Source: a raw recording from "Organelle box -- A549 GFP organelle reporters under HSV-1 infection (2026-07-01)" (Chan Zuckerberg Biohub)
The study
Live A549 human lung adenocarcinoma cells, each well carrying one GFP-tagged organelle marker, were left uninfected or given mCherry-tagged herpes simplex virus 1 (HSV-1) at MOI 3 and imaged on a spinning-disk confocal.

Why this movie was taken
It is one of 16 fields of infected well B6 with GFP-tagged CLTA, a marker for clathrin-coated vesicles; 9 fields of uninfected well A6 are the control. The collection records organelle reporters, cell shape and nuclei alongside the virus signal; this field was not chosen for any event. Four panels show the same field: top left, CLTA-GFP (maximum projection, which may not span the full cell depth); top right, label-free phase, one plane; bottom left, the virus's mCherry, which fills infected cells, one plane; bottom right, Hoechst (DNA), one plane. Seven frames, at 0, 3, 6, 9, 12, 15 and 18 h after virus was added; 0.351 µm per pixel. Cells can move, divide or detach unseen between frames. Fluorescence is shown at gamma 0.7 with fixed contrast, and the brightest parts can saturate. Bleaching, drift and focus are uncorrected. Fields of one well may overlap and are not independent replicates.

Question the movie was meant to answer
Over 18 h after virus addition, do the CLTA-GFP pattern, cell shape, DNA stain and mCherry signal change, and if so when and in which cells?

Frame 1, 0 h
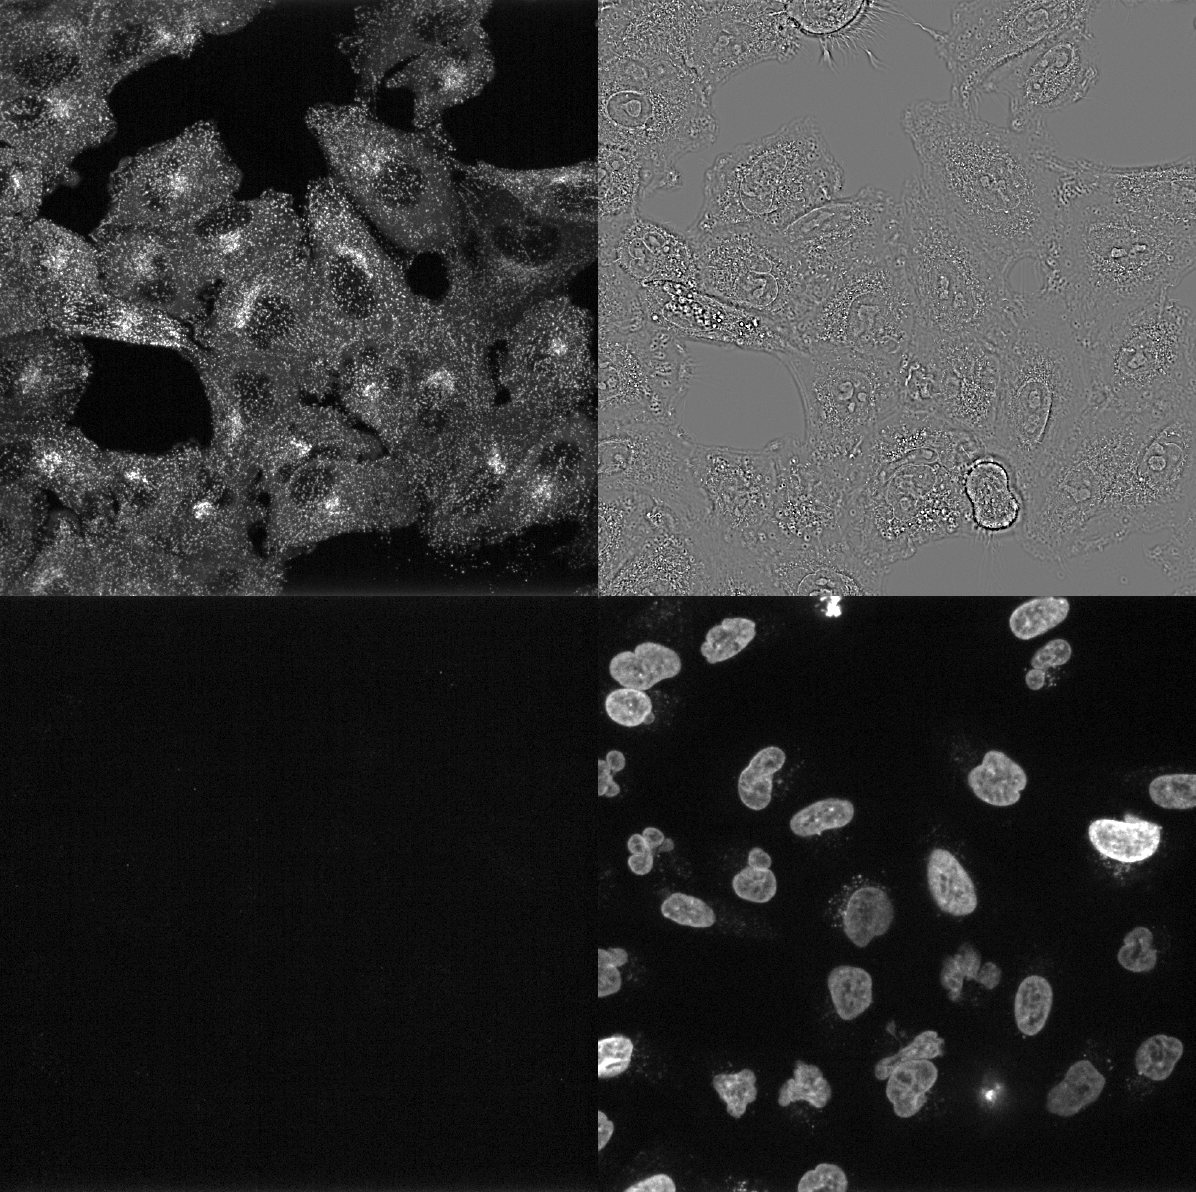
These A549 lung epithelial cells are running ordinary clathrin traffic, with no detectable viral gene expression yet. Clathrin light chain A is part of the triskelia that assemble into coats, which bud cargo inward at the plasma membrane and sort it at the trans-Golgi network and endosomes. Both pools show here: CLTA-GFP puncta are scattered across each spread cell, and a brighter cluster sits beside most nuclei, probably trans-Golgi and recycling endosomes. The diffuse haze is probably unassembled cytosolic clathrin.

HSV-1 is known to deliver its genome to the nucleus, replicate there in compartments that displace host chromatin, and acquire its final envelope from trans-Golgi or endosomal membranes. The experiment can therefore ask whether the juxtanuclear clathrin pool, nuclei and adhesion change as infection proceeds. The mCherry panel is essentially empty, as expected before the virus makes new protein; its few faint specks cannot be identified as virions.

Most cells are flat and joined in a patchy sheet, with visible nucleoli. The baseline is not uniform, though: several nuclei are already lobed or split into small bodies, as in uninfected fields, and one elongated cell is packed with refractile granules or vacuoles. Two cells are rounded over compact, very bright DNA, and the lower one is waisted, so both are probably in mitosis, though dying cells can also condense their DNA. Such features cannot later be credited to the virus by themselves.

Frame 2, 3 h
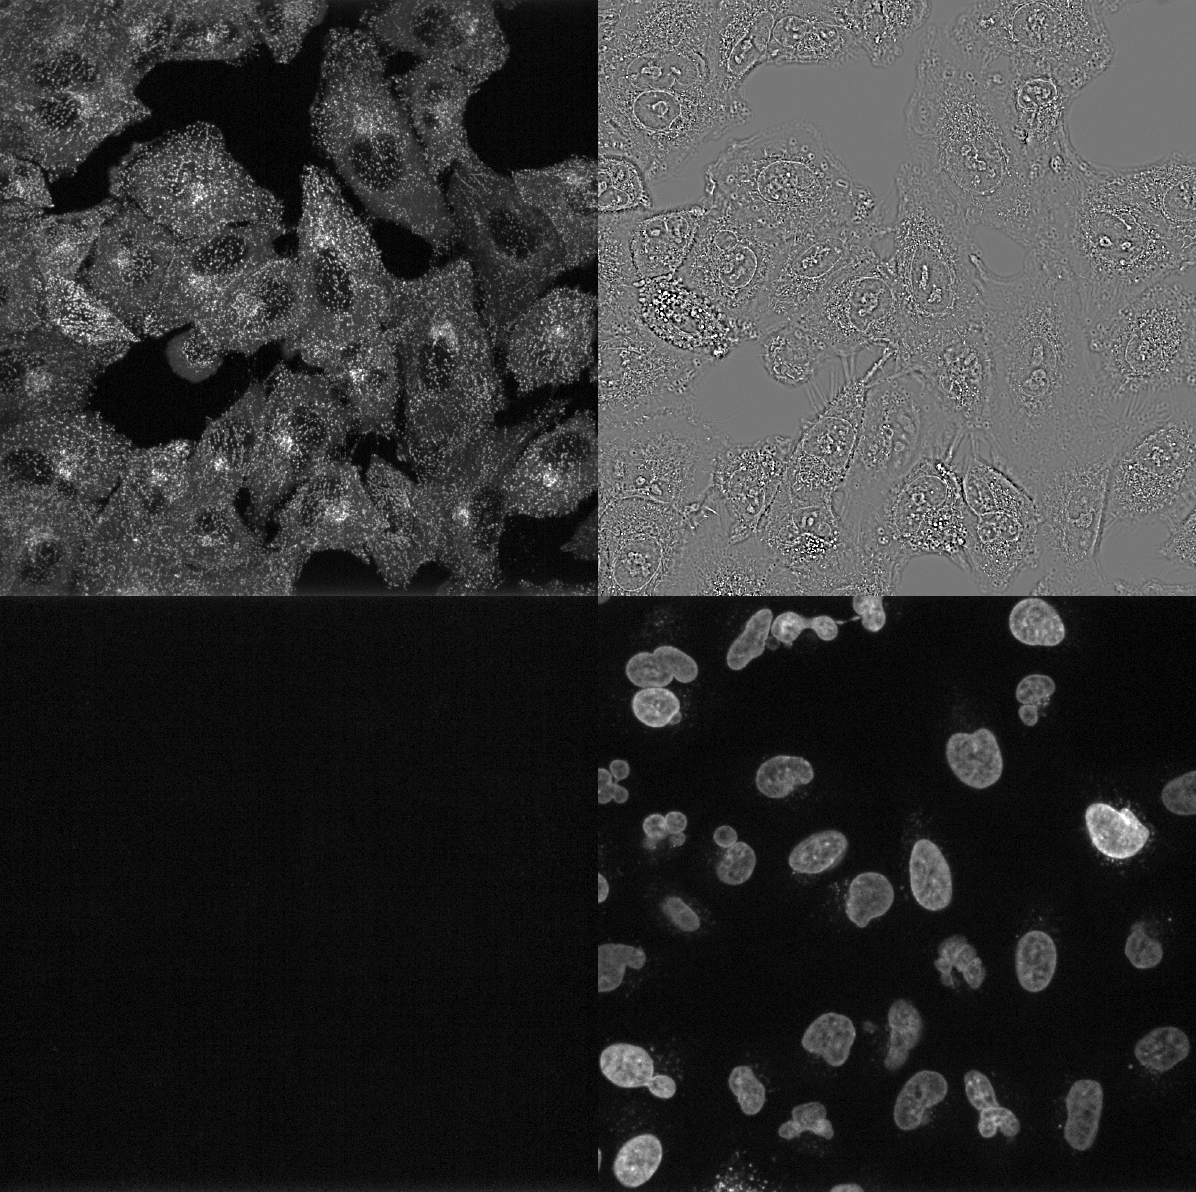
The cells are still moving and dividing, with no detectable viral gene expression yet. HSV-1 genomes may already have reached nuclei and begun immediate-early transcription, but the mCherry panel stays empty, so infection can be neither assigned to a cell nor ruled out.

The two rounded cells with compact, bright DNA have probably completed mitosis. Spread cells now occupy both places, with decondensed but lobed nuclei; at the upper site a thin DNA thread joins two nuclei, consistent with a chromatin bridge from faulty segregation. Such errors could also produce the lobed, split nuclei seen at baseline, without the virus.

Most interphase nuclei keep their texture and nucleoli. CLTA puncta remain scattered and many juxtanuclear clusters persist; some look weaker, a change too small to separate from focus or ordinary trafficking. The granule-packed cell has shortened and its nucleus looks smaller and dimmer, probably stress that predates infection.

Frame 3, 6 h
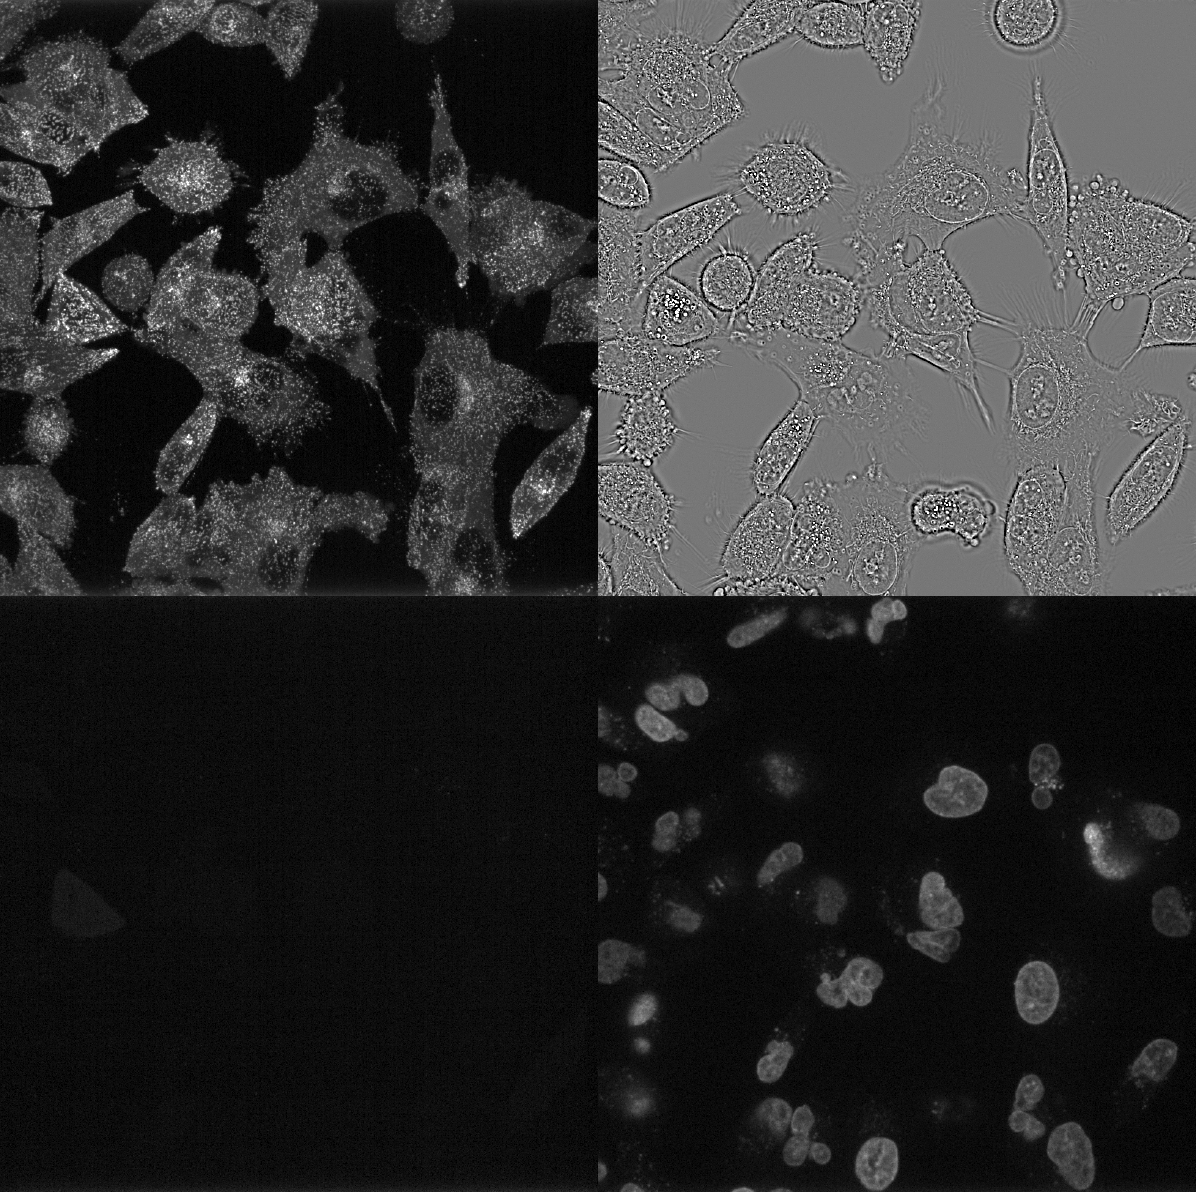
The sheet is coming apart: between 3 and 6 h many cells pulled in their edges, lost contact with neighbours and became spindle-shaped or rounded, and the area they cover fell from about 81% to 56% of the field. Thin retraction fibres still tether several to the substrate, and faint CLTA puncta remain in the cleared gaps, so adhesions are probably yielding as the cortex contracts. Uninfected fields kept spreading over the same interval, so imaging alone does not explain it; virus or its inoculum probably does. In other infected cells HSV-1 ICP0 dismantles microtubules (PMC2882321), one possible route.

The first clear mCherry fills the granule-packed cell, now triangular, showing viral expression there. It is also barely detectable in a few others, including the right-hand spindle cell. Most contracted cells lack clear signal, perhaps because the reporter lags behind earlier viral proteins. Rounding is not all cytopathic either: one round cell holds faint paired DNA bars, probably anaphase.

CLTA puncta persist, so clathrin coats are not globally lost. Juxtanuclear clusters are less distinct in several cells, though thicker cells superimpose more puncta in projection. Many nuclei look dim or blurred, probably lifted out of the plane; one formerly bright nucleus is partly blurred into a crescent, probably for the same reason.

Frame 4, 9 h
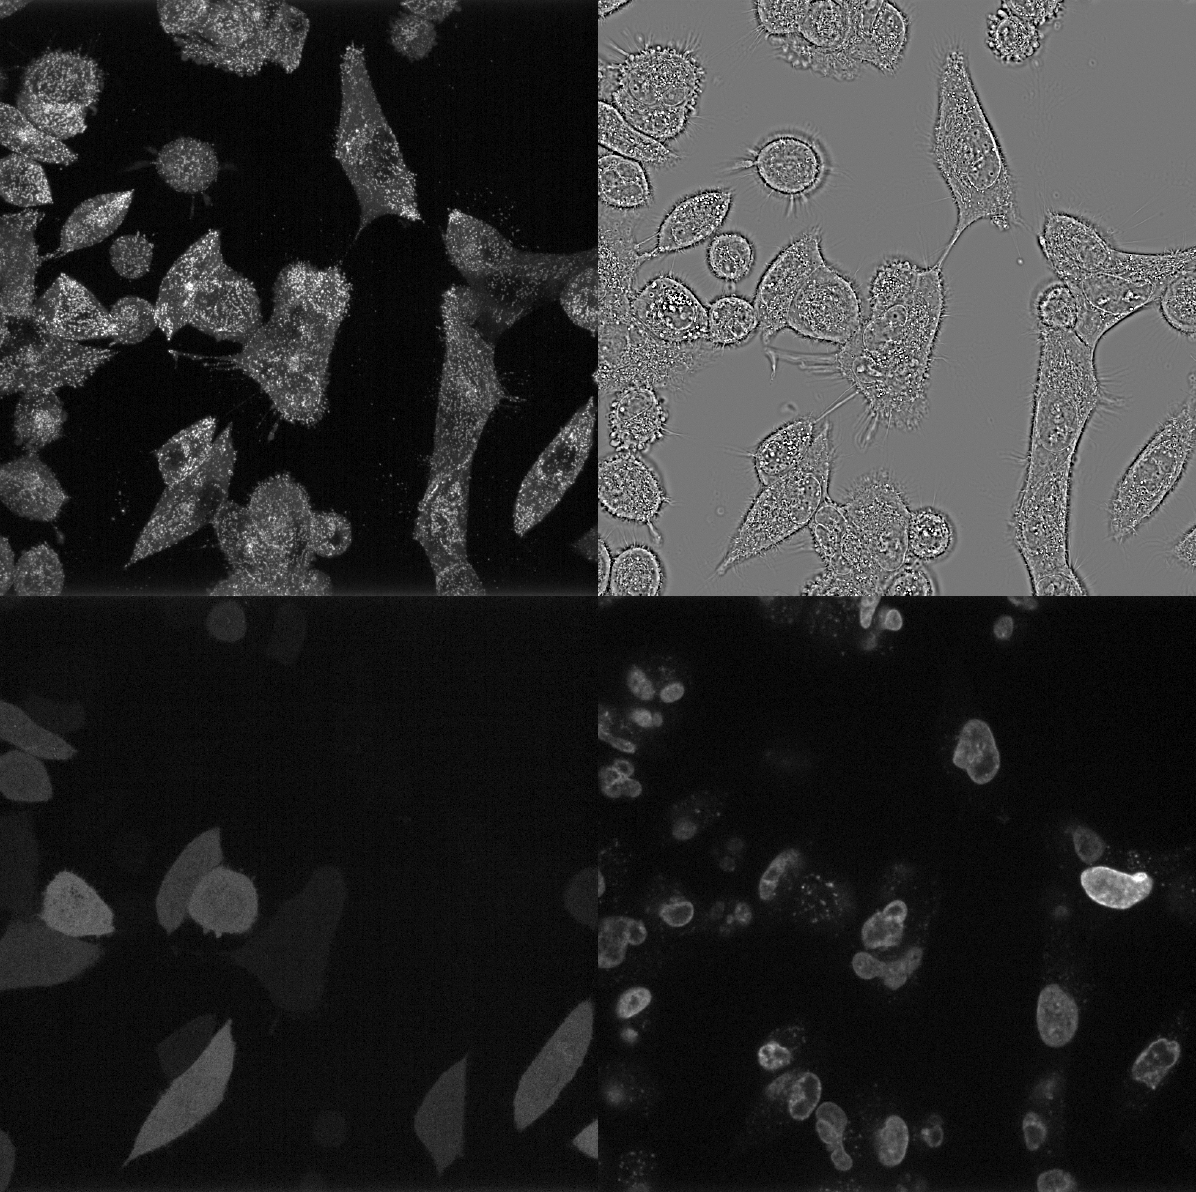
Viral gene expression has now spread through much of the field: between 6 and 9 h mCherry rose further in the triangular cell, became clear in about a dozen others and is faint in several more. Cells probably received different genome numbers or began transcription at different times; in Vero cells at similar dose, onset varies by more than 3 h (PMC5671993). Contraction continues, yet the strongly retracted upper cell and several rounded cells have little or no mCherry, so shape and reporter are not tightly coupled; a single plane could also miss rounded cells.

The cell with paired DNA bars has divided: two smaller cells, joined by a fine bridge, have decondensed but split nuclei and equally faint mCherry. Two cells near the centre have drawn together into one large outline with several nuclear bodies and even, weak mCherry, so they may have fused or may only overlap.

In mCherry-positive spindle cells near the lower edge, DNA now lines the nuclear rim around a darker interior, consistent with replication compartments pushing host chromatin outward. The very bright bean-shaped nucleus lies in a cell without clear mCherry.

CLTA coats persist, but the right-hand spindle cell's juxtanuclear cluster has dispersed into puncta. The reporter-dark upper cell of the long right-hand strip shows similar loss, while one mCherry-positive cell keeps a focus, so this reorganisation does not simply track mCherry.

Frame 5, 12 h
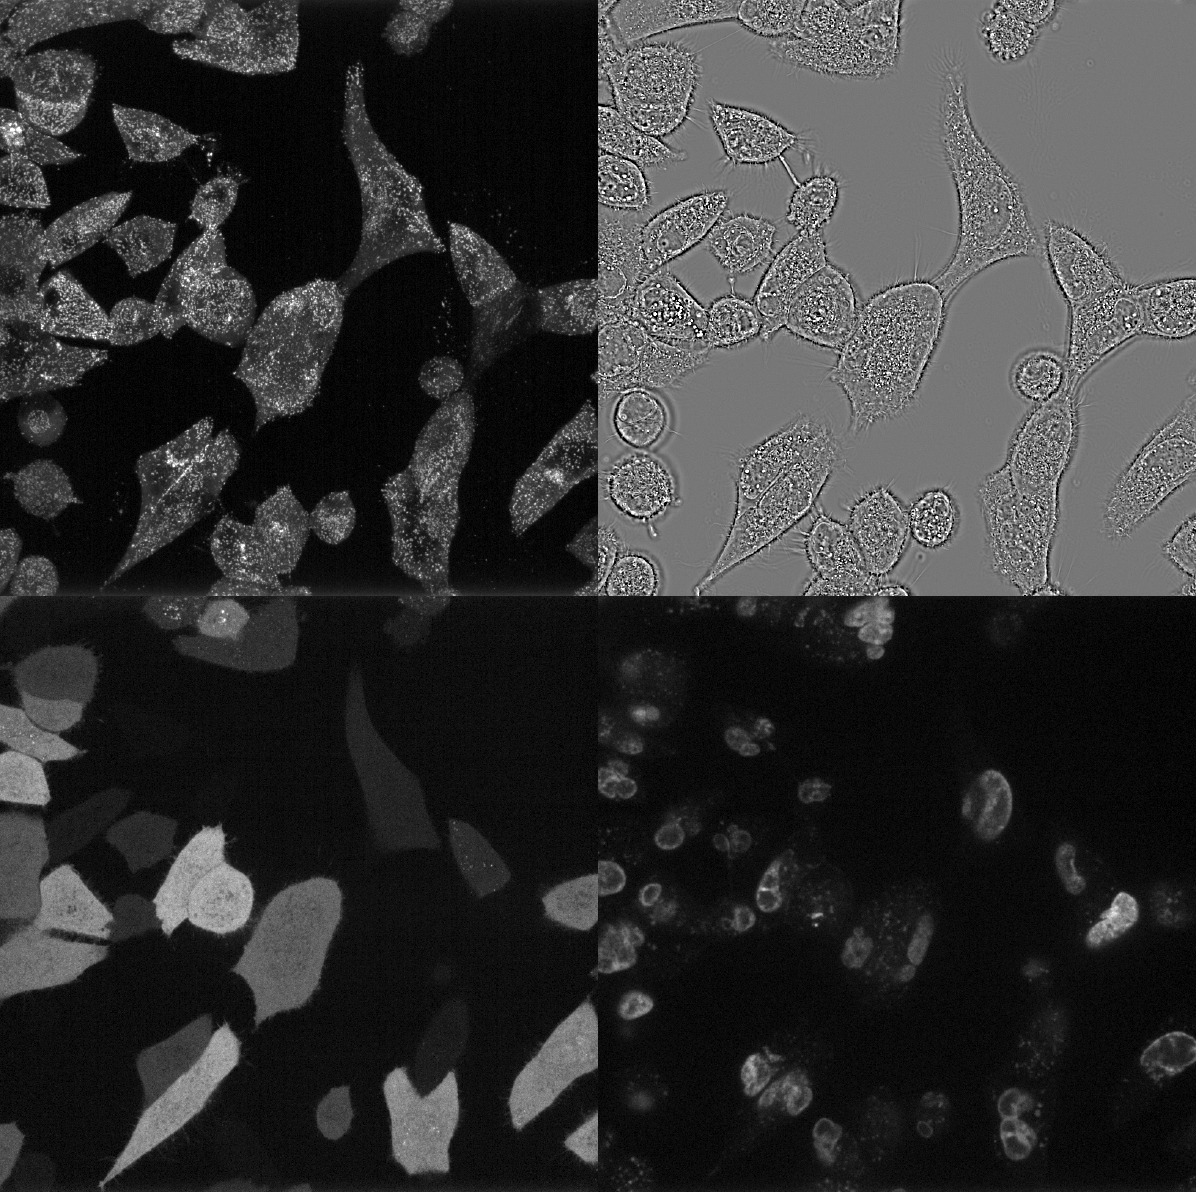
Viral gene expression is now accelerating across the population: between 9 and 12 h mCherry rose strongly in nearly all cells that already had it and appeared in others. These include the strongly retracted upper cell and the wedge-shaped cell of the right-hand group, so in both cells retraction preceded detectable reporter. mCherry puncta in a few cells could be aggregates or lysosomal material; they do not identify virions.

Not all rounding was viral. The tethered round upper-left cell has been replaced by two very faintly expressing cells joined by a thin bridge, probably daughters after mitosis. One of the pair born by 9 h has flattened, but a bridge and a faint DNA thread still tie it to its round sister, consistent with delayed abscission around trapped chromatin. At the left edge, by contrast, a blebbing, reporter-dark cell has swollen into a smooth ball with CLTA puncta left mainly around its nucleus, so it is probably dying.

In the right-hand spindle cell the rim-bounded nucleus is slightly larger (about 210 to 230 µm² in plane), consistent with growing replication compartments, and a bright juxtanuclear CLTA focus has returned. Ring-like nuclei also occupy the mCherry-bright cell of the lower strip. The intensely stained nucleus presents a smaller outline, which tilt could explain, and its cell remains almost mCherry-dark. CLTA puncta persist even in strongly expressing cells, so there is still no uniform loss of clathrin coats.

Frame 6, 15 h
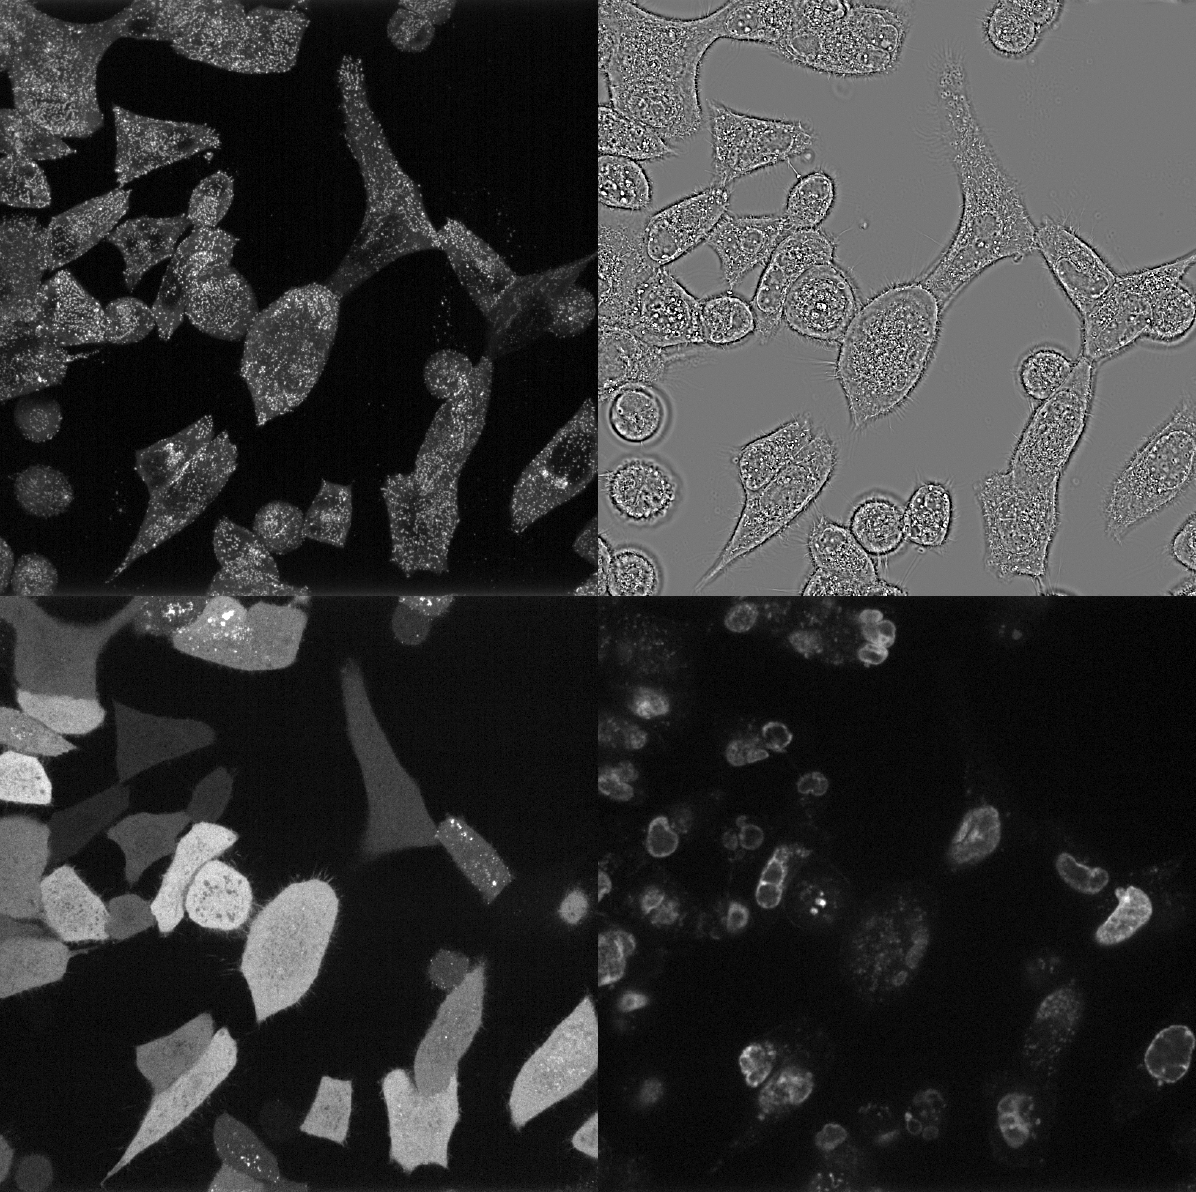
Viral expression has now reached most of the field, and some neighbouring cells are probably fusing. At upper left a round mCherry-positive cell and an almost dark cell above it have become one broad cell with no visible border and mCherry throughout. Along the upper edge, a bright round cell and the dim flat cell beside it differed more than threefold at 12 h and now nearly match. Overlap with converging expression is not excluded, because HSV-1-infected cells usually fuse rarely (PMC5962101).

mCherry rose in many weakly expressing cells, most clearly the upper cell of the long right-hand strip. The two upper-left daughters now both show faint mCherry at similar levels, and a fine bridge with a DNA thread still joins them. Infection before division, sharing through the bridge or separate later infection could explain this. The bean-shaped-nucleus cell is barely above background and several round cells remain dark.

mCherry has gathered into bright bodies in the wedge-shaped cell and some cells along the upper edge. Many are too large for single virions, so aggregates or lysosomes are likelier. The brightest round cell excludes mCherry from more numerous vacuole-like spaces and still contains compact DNA spots, suggesting damage but not proving death.

The right-hand spindle cell keeps a rim-bounded nucleus and its juxtanuclear CLTA focus. The large central cell's puncta look more evenly scattered.

